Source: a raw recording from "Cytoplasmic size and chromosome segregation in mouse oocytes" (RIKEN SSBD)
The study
The authors artificially halve or double the cytoplasm of mouse oocytes, film controls alongside, and ask whether cytoplasmic size affects the acentrosomal spindle and chromosome segregation in meiosis I.

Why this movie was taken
It is one of many recordings made to compare oocytes of different cytoplasmic size. Whether this oocyte was halved, doubled or a control was not recorded, and it was not chosen for what it shows. Live confocal imaging. Left panel: fluorescence, a maximum projection of 11 planes 4 µm apart; green (EGFP) is probably spindle microtubules and magenta (mCherry) probably chromosomes, both inferred because the archive names no markers. Right panel: transmitted light, middle plane only. The field is 53 µm wide (0.119 µm per pixel) and may not hold the whole cell. 199 frames, about 5.04 min apart, 0 to 998.4 min; the stage at the first frame is not recorded. 18 frames are missing and black. Whole-field jumps are probably the microscope re-centring. Images are smoothed, gamma 0.8, with fixed contrast per channel; a weak channel may show mostly background, and bleaching is uncorrected.

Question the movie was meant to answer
How do the spindle and chromosomes behave over time in this oocyte, for comparison between oocytes with different amounts of cytoplasm?

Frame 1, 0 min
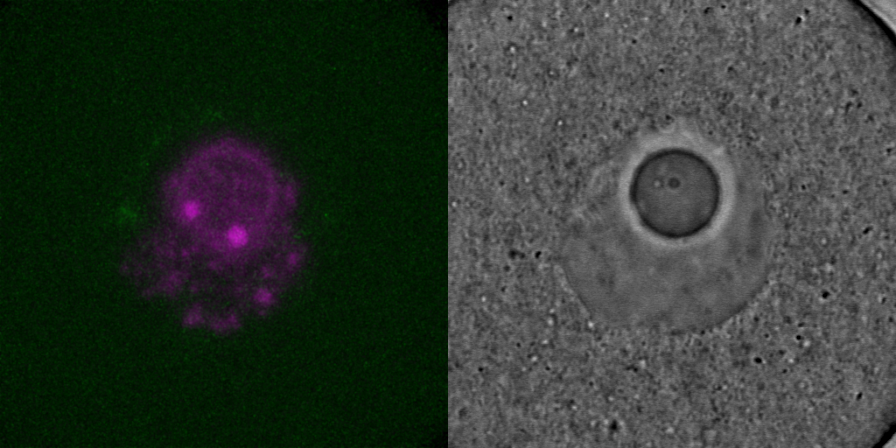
This is a fully grown mouse oocyte still in prophase I, with its germinal vesicle (the large nucleus) present. That nucleus is about 25 µm across, clear against the granular cytoplasm, with a sharp lower border indicating an envelope that still separates the two compartments. Inside sits a dense nucleolus of about 10 µm. The presumed chromosome marker forms a rim around it, with two bright spots, probably clustered pericentromeric heterochromatin, and fainter patches toward the nuclear edge. Rimmed chromatin like this is known from oocytes that are competent to resume meiosis. No spindle exists yet: the presumed microtubule marker shows only weak patches just outside the nucleus, possibly microtubules around organizing centres.

In mouse oocytes generally, high cAMP keeps CDK1 inactive. When CDK1 activates, the envelope breaks down and chromosomes condense into bivalents. Lacking centrosomes, the cell builds its spindle from many acentriolar organizing centres plus microtubules nucleated near chromatin. The spindle becomes bipolar, aligns the bivalents, moves to the cortex and expels half the chromosomes into a polar body, with the checkpoint delaying anaphase until attachments suffice. The experiment asks whether cytoplasmic volume alters spindle assembly or the accuracy of segregation. This oocyte's volume class is unknown, and only part of its edge is in view.

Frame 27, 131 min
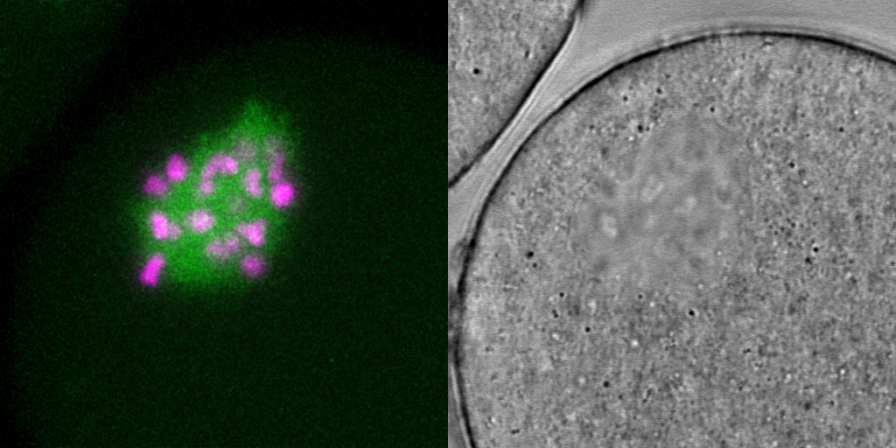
The oocyte has resumed meiosis and is in prometaphase I, with a microtubule mass growing around condensed chromosomes. At 76 min the germinal vesicle and nucleolus were still intact, though chromatin away from the nucleolus already looked thread-like. By 81 min both were gone and the chromatin had brightened into a compact tangle, so envelope breakdown falls between those two frames, presumably driven by CDK1.

The presumed microtubule marker was still at background at 91 min, first rose among the chromosomes at 96 to 101 min and was strong by 111 min. Assembly therefore lagged breakdown by about 15 to 20 min, then rose quickly, probably through Ran-GTP-stimulated nucleation near chromatin and organizing-centre activity. By 131 min the mass is about 24 by 17 µm and keeps granular organelles out.

The chromosomes have separated into discrete bodies, probably bivalents, many at the mass's edge. In other mouse oocytes, microtubules push bivalents outward before alignment; the same may be happening here. One side tapers, perhaps an incipient pole, but there is no clear bipolar axis or metaphase plate. The chromosomes already lie off-centre, about 21 µm from the nearest visible cortex at breakdown and 16 µm at 131 min.

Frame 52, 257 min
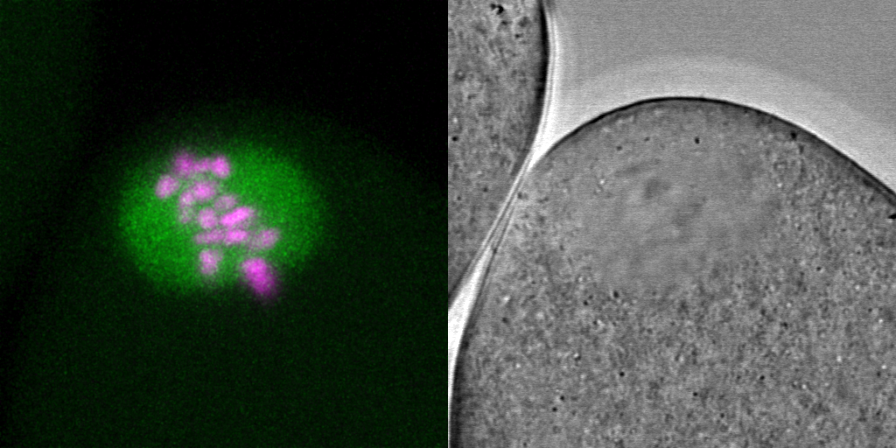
The oocyte has turned its ball of microtubules into a bipolar spindle and is now gathering its bivalents toward the middle. From 151 to 192 min the mass stayed roundish, with most bivalents at its surface, which supports the outward-pushing idea. The taper seen at 131 min did not persist, so it was probably not a stable pole.

By 217 min the mass was lengthening and microtubule-rich regions free of chromosomes had appeared on opposite sides. The bivalents then formed an open ring at 237 min, probably a prometaphase belt seen obliquely, and a band between the two halves by 247 to 257 min. Part of that last change could be spindle rotation. The spindle is now about 24 by 17 µm, with broad ends. In other mouse oocytes, kinesin-5 sliding and organizing-centre sorting drive this elongation.

The band is still loose, and one bivalent body lies at the spindle's edge, so alignment is incomplete: late prometaphase, with no segregation. The chromosomes have also come closer to the visible cortex, from about 16 µm away at 131 min to 14 µm by 141 min, and they remain about 13 to 14 µm away at 257 min. That fits early movement toward the surface, which in mouse oocytes depends on actin (PMC11095938), although rolling of the oocyte could add to it.

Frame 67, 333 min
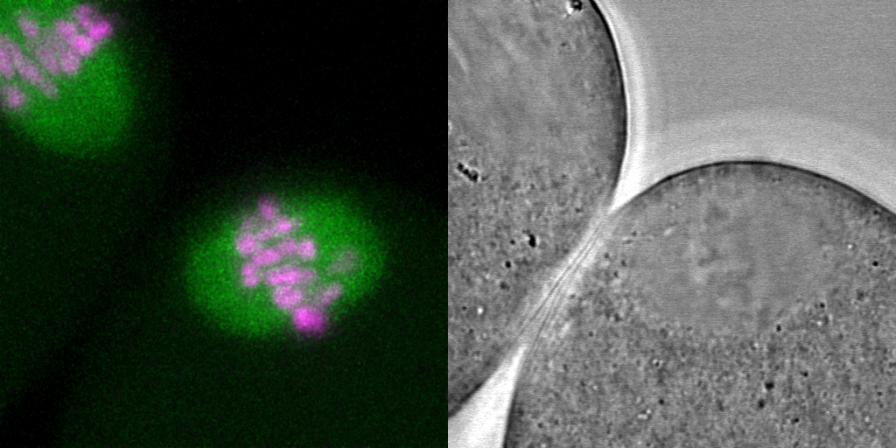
The oocyte is holding a bipolar spindle while its bivalents keep adjusting around the equator, so this is still late prometaphase. The spindle remains about 23 by 17 µm with broad ends, suggesting that its rapid elongation has paused. It tilts back and forth, so the narrow band at 272 min and the wider ones afterwards may partly reflect viewing angle.

By 292 to 308 min several bivalents lie lengthwise along the spindle axis, as expected if homologous kinetochores are being pulled toward opposite poles. Fainter bodies lie nearer one pole at 323 and 333 min, probably one or two bivalents still correcting their attachments, though depth could dim them. The bright body at the spindle's edge on the equator keeps recurring, so its position at 257 min was weak evidence of misalignment.

No homologues have separated, consistent with the checkpoint still restraining APC/C. The chromosomes edge only slightly nearer the cortex, from about 13 to 12 µm, so any migration is now slow. The neighbouring oocyte, now partly in view, also has a chromosome band on its spindle.

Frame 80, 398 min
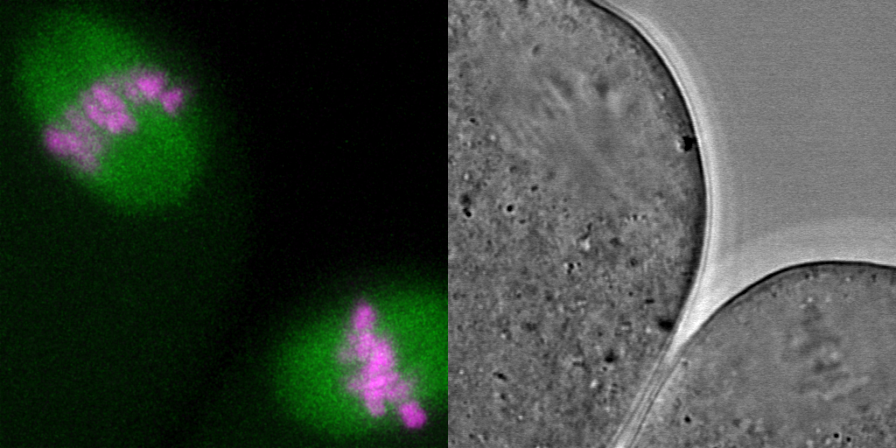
The oocyte now appears to be bringing its bivalents into a metaphase-like plate, about 5.3 h after envelope breakdown. At 343 and 353 min they were spread over roughly 11 to 13 µm along the spindle, many lying lengthwise along its axis. By 378 min most had gathered, with fainter bodies trailing toward one pole, and at 398 min they form a narrow, uneven band about 6 µm thick. Bipolar kinetochore attachment and chromosome-arm forces probably drive this. However, the spindle looked rounder during the spread phase, so tilt explains part of the narrowing and the plate may not be final.

The bright body at the spindle's edge, treated earlier as one, resolves into two at 343 to 363 min and merges again by 378 min. It is probably two neighbouring bivalents overlapping in projection, not homologues separating.

The chromosomes stay about 12 µm from the cortex while both oocytes shift across the field together, so the spindle makes no further clear approach in this interval. The neighbour's bivalents also remain at their equator, and neither cell has entered anaphase.

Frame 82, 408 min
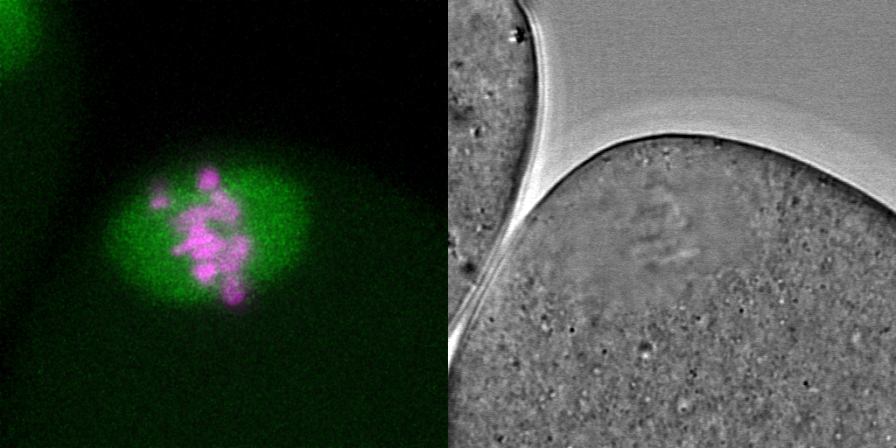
The oocyte has not kept the narrow plate seen at 398 min: its bivalents have loosened again within 10 min, so the plate was transient and alignment is still late prometaphase. At 403 min two bodies at the end of the band nearest the cortex stood apart from the main group. By 408 min the band is about 9 µm wide along the spindle axis, with a gap in it, and one small, faint body, perhaps one of those two, lies several micrometres off toward the pole nearer the neighbour. This bivalent probably has an unstable or one-sided attachment that it must release and remake.

The spindle keeps its length, about 24 µm, and a similar orientation, so simple tilt explains this loosening less well, although rolling about its long axis could still rearrange the bivalents in projection. Displacement on one side only, without two separating sets, argues against anaphase. The spindle remains just beneath the cortex, its long axis roughly parallel to it, with no clear migration.

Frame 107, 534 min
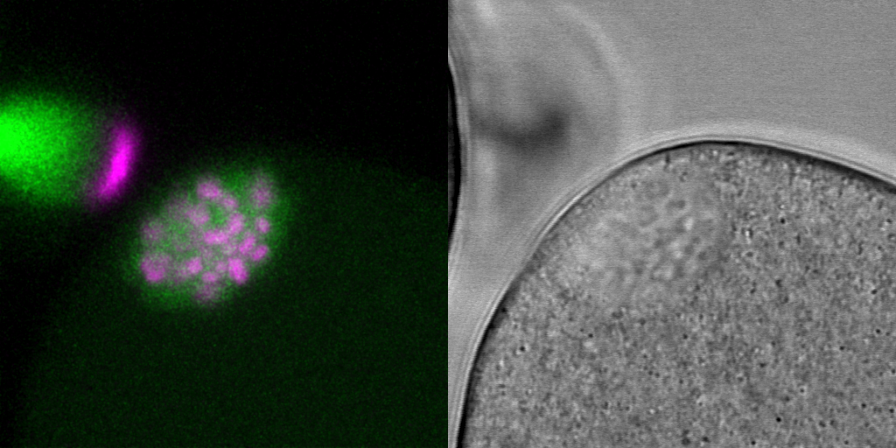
The oocyte has aligned its straying bivalent, and its spindle has then turned so that we see it nearly pole-on. At 429 min one body still lay off toward the pole; by 439 to 449 min it had joined a compact band, consistent with a corrected attachment. The spindle begins to turn at 459 min, and from 469 min about 20 separate bodies, matching the mouse's 20 bivalents, fill a disc roughly 15 µm across, close to the earlier band's length. This is best read as the plate face-on, not scattered chromosomes. The spindle, or the whole oocyte, could have rolled. The disc lies about 10 µm from the cortex at 534 min.

Homologue separation along the viewing axis would be hard to see, but the bodies remain spread out instead of compacting into a dense set, so metaphase I is likelier than anaphase.

The neighbour has entered anaphase I well before ours. Its cortex bulges at 489 min, a tight chromosome bar appears at 499 min, and by 504 to 509 min that bar caps a brightening microtubule mass. The neighbour drifts in and out of depth, but at 534 min the same bar lies beside a rounded bulge, probably a forming polar body. Our oocyte lags, about 7.6 h after breakdown, perhaps because its checkpoint remains active.

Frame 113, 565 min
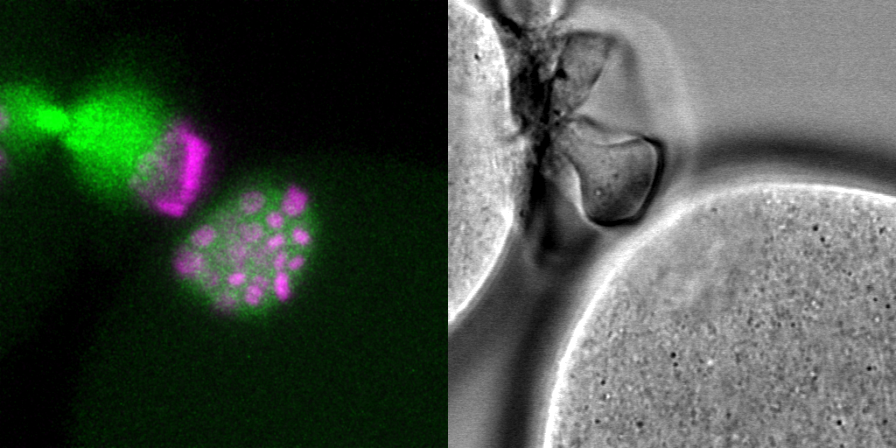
Our oocyte is still holding metaphase I while its neighbour finishes dividing. About 8 h after envelope breakdown, its bivalents still appear as roughly 20 separate compact bodies across a disc about 15 µm wide. Small rearrangements between frames fit bivalents shifting within a plate seen nearly pole-on. No body breaks away and no dense set forms, so there is no sign of anaphase, although early separation along the viewing axis could be missed.

The neighbour is now clearly in telophase I. Its microtubules narrow to a bright bridge at 545 to 565 min, the pattern expected as a contractile ring squeezes the central spindle into a midbody. The outer chromosome set appears as an oblique ring or cup, and by 565 min faint chromosome signal beyond the bridge probably marks the retained set. A clear, folded body beside the neighbour overlaps the outer set and is probably its polar body, which changes shape. The lag is real, but its cause, whether checkpoint activity, volume or a later start, remains open.

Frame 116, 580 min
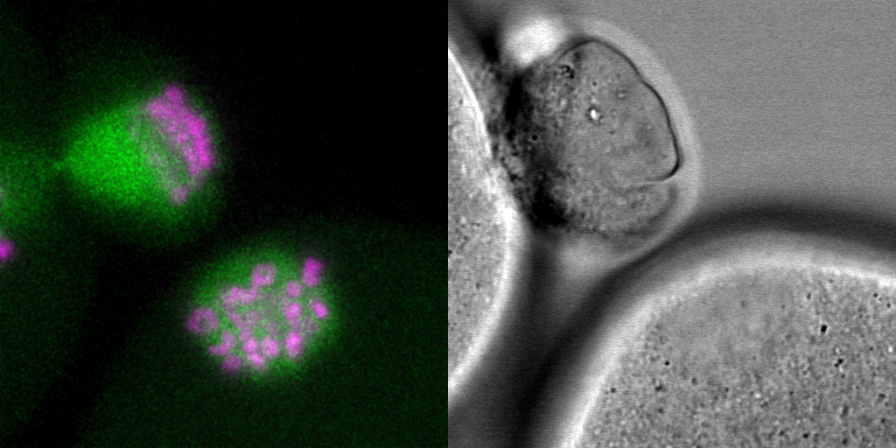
Our oocyte still holds metaphase I, about 8.4 h after envelope breakdown. At 570 min many bivalents appear together as pale spots in the single transmitted-light plane, so they lie at roughly one depth. That strengthens the view of a plate seen pole-on rather than bivalents scattered through the spindle. The spots vanish again as focus shifts. Bivalents jostle, and some look ring-like or touch by 580 min, but the disc stays about 15 µm across, with no sign of anaphase. Early separation along the viewing axis remains the main alternative.

The neighbour is advancing through cytokinesis. Its microtubule bridge has become a thin, dimmer point by 580 min, probably as the ring closes and midzone microtubules disassemble, though a depth change may add to the dimming. The retained chromosomes are now visible beyond it. Its folded polar body appears fuller and rounder from 575 min and encloses the outer set, supporting its identity; focus may exaggerate the swelling.

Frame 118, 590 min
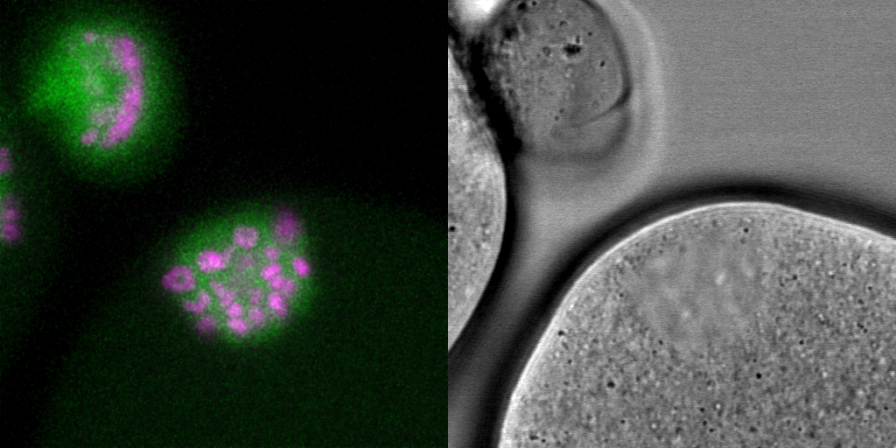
Our oocyte stays in metaphase I, about 8.5 h after envelope breakdown, with its bivalents still separate across a disc of similar size. With the cortex now in focus, the middle plane shows pale chromosome spots in an organelle-poor spindle area just inside a smooth cell edge, which adds support for a plate seen nearly pole-on. No bulge or furrow appears there. Several bodies look ring-like, perhaps homologues joined by chiasmata near both ends, or bivalents viewed end-on. The body nearest the cortex blurs by 590 min, probably by shifting in depth; that alone is not segregation, though early separation along the viewing axis remains possible.

The neighbour is in late telophase I. Its outer chromosomes now curve around a more diffuse microtubule signal within the polar body, and the tapered bridge looks less distinct, consistent with spindle disassembly. The neighbour has shifted relative to our oocyte, so rolling could contribute to both changes and expose more of its retained chromosomes. Complete abscission is not shown.

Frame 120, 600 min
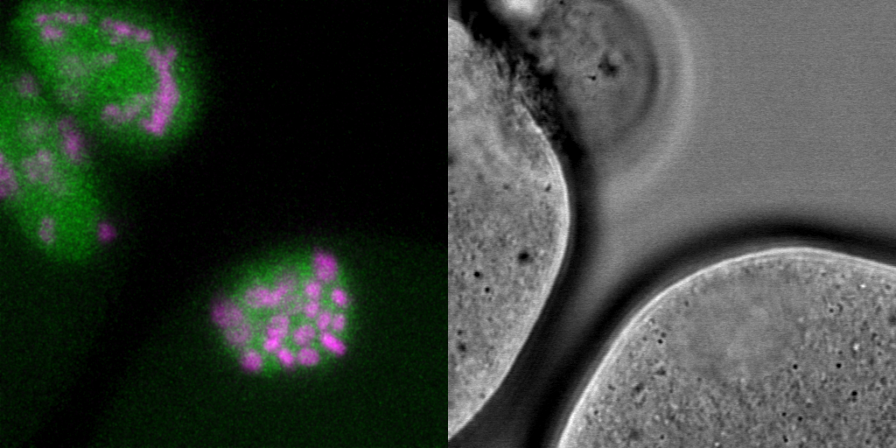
The neighbour has left telophase I and is probably reorganising for meiosis II, while our oocyte still holds metaphase I. By 595 min the neighbour's microtubule bridge is no longer visible, and by 600 min a dark gap separates two broad microtubule-rich regions, one in the polar body and one in the oocyte. This supports midzone disassembly, though it does not prove abscission. Both chromosome sets loosen: the polar body's compact arc opens into a wider, broken line, and the retained set appears as scattered bodies, one at the edge of its microtubule mass. Mouse oocytes normally rebuild a spindle without an intervening nucleus, so this is probably early prometaphase II, although the neighbour's shift into view and possible rolling exaggerate the suddenness.

Our oocyte, about 8.7 h after breakdown, keeps its separate bodies in a disc about 15 µm across. Fewer look ring-like and those on one side blur, probably through plate tilt. No anaphase is visible.

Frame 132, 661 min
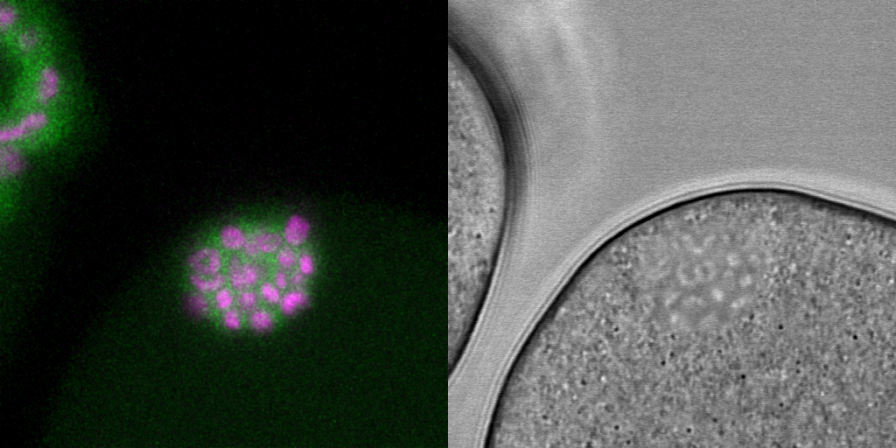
Our oocyte keeps its bivalents paired in metaphase I for another hour, to about 9.7 h after envelope breakdown. Roughly 20 bodies still fill a disc about 15 µm across, and pale chromosome spots and rings repeatedly come into focus together in the single transmitted plane, most clearly at 610 and 661 min. This supports a plate seen near pole-on. At 640 min microtubules showed beyond the chromosomes on the cortical side, but the even disc returned by 650 to 661 min, so the spindle probably tilted briefly. With no bulge, furrow or doubled chromosome set, the hidden anaphase I allowed for earlier is now unlikely. Continuing checkpoint activity could explain the wait, but nothing here measures it.

The neighbour is probably rebuilding a meiosis II spindle. Its retained chromosomes, scattered at 600 to 610 min, form a cluster by 620 to 630 min beside a rounded microtubule lobe free of chromosomes, as one half-spindle would look; the other half is not resolved, and the set leaves view by 661 min. Its polar body keeps microtubules, with separate chromosomes around a signal-poor centre. From 630 to 645 min a third body with its own chromosome bar and microtubules passes beside it, probably another oocyte's polar body.

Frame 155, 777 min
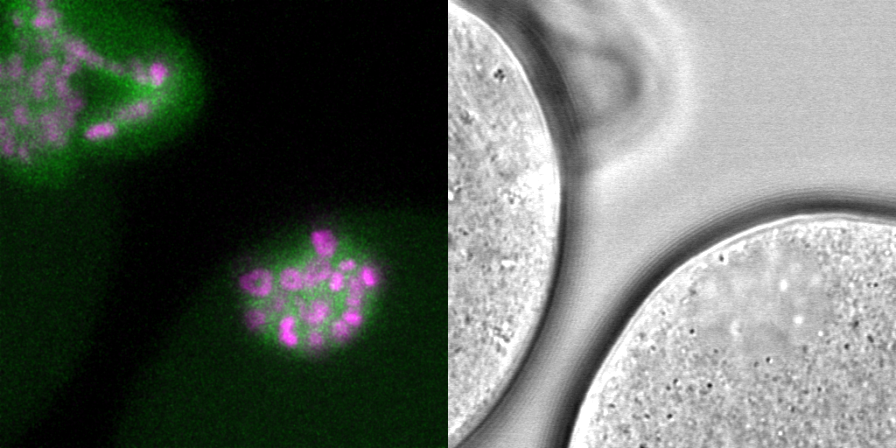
Our oocyte still has not divided, about 11.7 h after envelope breakdown, so its metaphase I has become a prolonged hold. Its bivalents remain separate in a disc about 15 µm across, and at 701 and 716 min many were in focus together, again favouring a plate seen near pole-on. One side repeatedly blurs, probably through tilt. A body near the cortex shifts along the rim and stands increasingly apart from its neighbours; it could be a loosely held bivalent, but its distance from the plate centre hardly grows, so it is not clearly escaping. With no furrow, bulge or second chromosome set, APC/C has probably not triggered anaphase. Persistent checkpoint signalling or weak APC/C activation could explain this; neither is measured.

In the neighbour, chromosomes in the polar body now form a V around a signal-poor gap. The retained set is back in view as many separate, condensed bodies amid microtubules, which supports entry into meiosis II without a nucleus, although no bipolar spindle is resolved and overlap with the polar body's chromosomes is possible.

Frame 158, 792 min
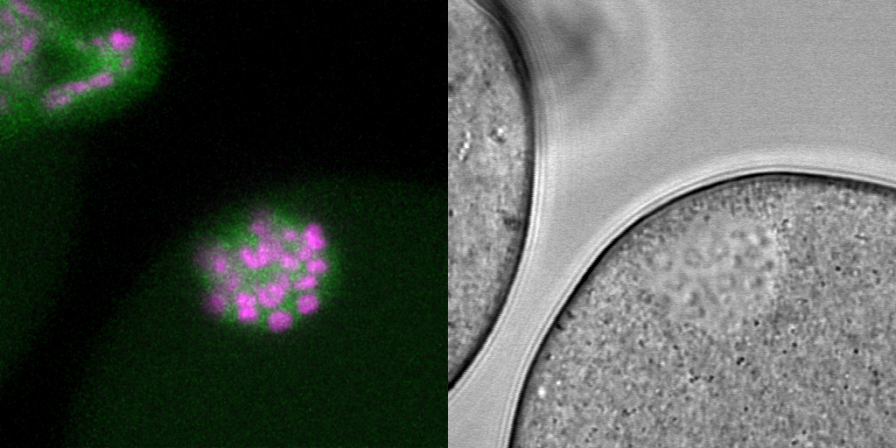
Our oocyte still holds metaphase I, about 11.9 h after envelope breakdown, and the bivalent that had stood apart near the cortex now lies closer to the others. That body projects clearly beyond the rim at 777 min, but sits nearer its neighbours by 787 min and looks like a fainter member of the disc at 792 min. This weakens the earlier suggestion that it was loosely held; spindle forces may have drawn it back, although plate tilt could produce the same shift, since the bodies on the adjoining side also blur.

At 792 min many chromosome spots are in focus together within the organelle-poor spindle area, again favouring a plate seen nearly pole-on. The disc remains about 14 to 15 µm wide, with no furrow, bulge or second chromosome set, so the homologues have probably not separated.

The neighbour's polar body keeps its V of chromosomes, but its retained set is moving out of view, so progress into meiosis II cannot be judged.

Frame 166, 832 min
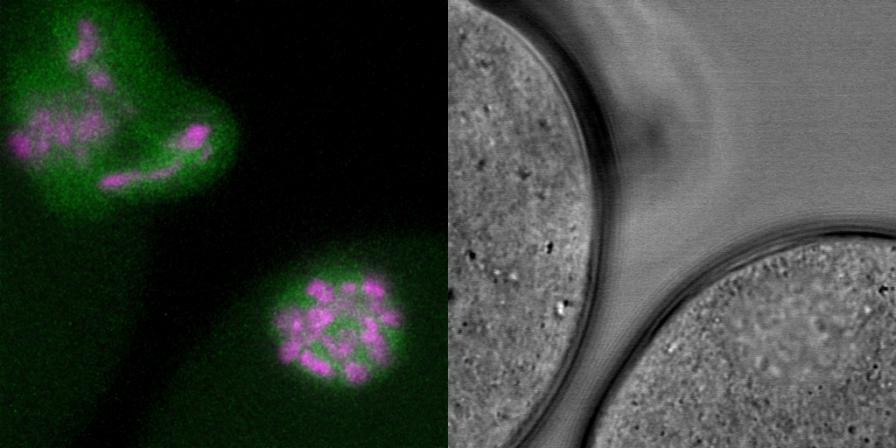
Our oocyte still holds metaphase I, about 12.6 h after envelope breakdown, and the shapes of its bivalents suggest that homologues remain joined. The side that was blurred at 792 to 797 min sharpens by 802 min, probably as the plate tilts back. A body at the rim facing the neighbour then shows a hollow ring from 802 to 817 min, clearest at 812 to 817 min, when some inner bodies also look ring-like. It blurs at 822 min and is a ring again at 827 min. Its persistence makes a true loop likely, perhaps chromosome arms held between two chiasmata and seen along the spindle axis. The rim blurs again by 832 min, but the disc stays about 15 µm wide, with no furrow, bulge or second set.

More of the neighbour's chromosomes drift into view: an arc in its polar body, a broad cluster that is probably the retained set, and a separate streak that could belong to either. All remain condensed amid diffuse microtubule signal, but no bipolar meiosis II spindle is resolved.

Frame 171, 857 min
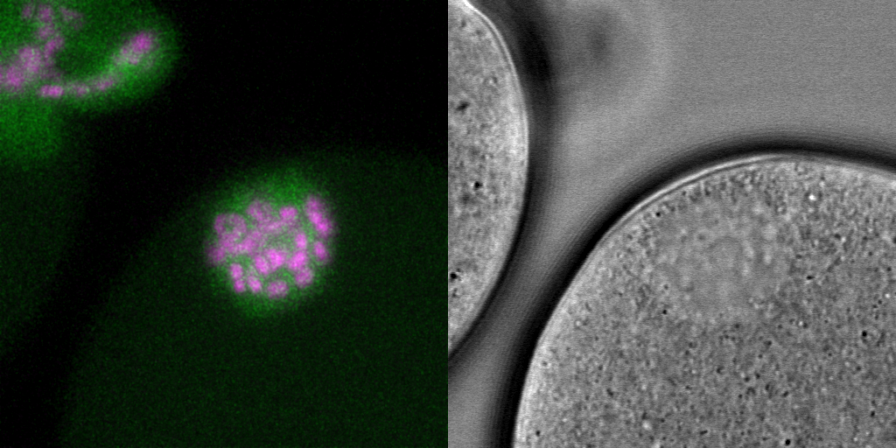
Our oocyte still holds metaphase I, about 13 h after envelope breakdown, and its bivalents keep the shapes of joined homologues. The body at the rim facing the neighbour, blurred at 832 min, is a hollow ring again by 837 to 842 min and remains one through 857 min, while several inner bodies also look ring-like at 837 and 852 min. Its return at the same place supports a true loop, probably chromosome arms held by two chiasmata, which would require arm cohesin to remain uncut.

At 857 min microtubules show beyond the bivalents toward the cortex, and more weakly on the opposite side, probably because the spindle has tilted and exposed parts of both halves. The disc stays about 15 µm across, with no furrow, bulge or second chromosome set, so this is not evidence of anaphase.

The neighbour's polar-body arc looks more beaded by 857 min, as separate condensed chromosomes would, but its retained set is leaving view and still shows no bipolar spindle.

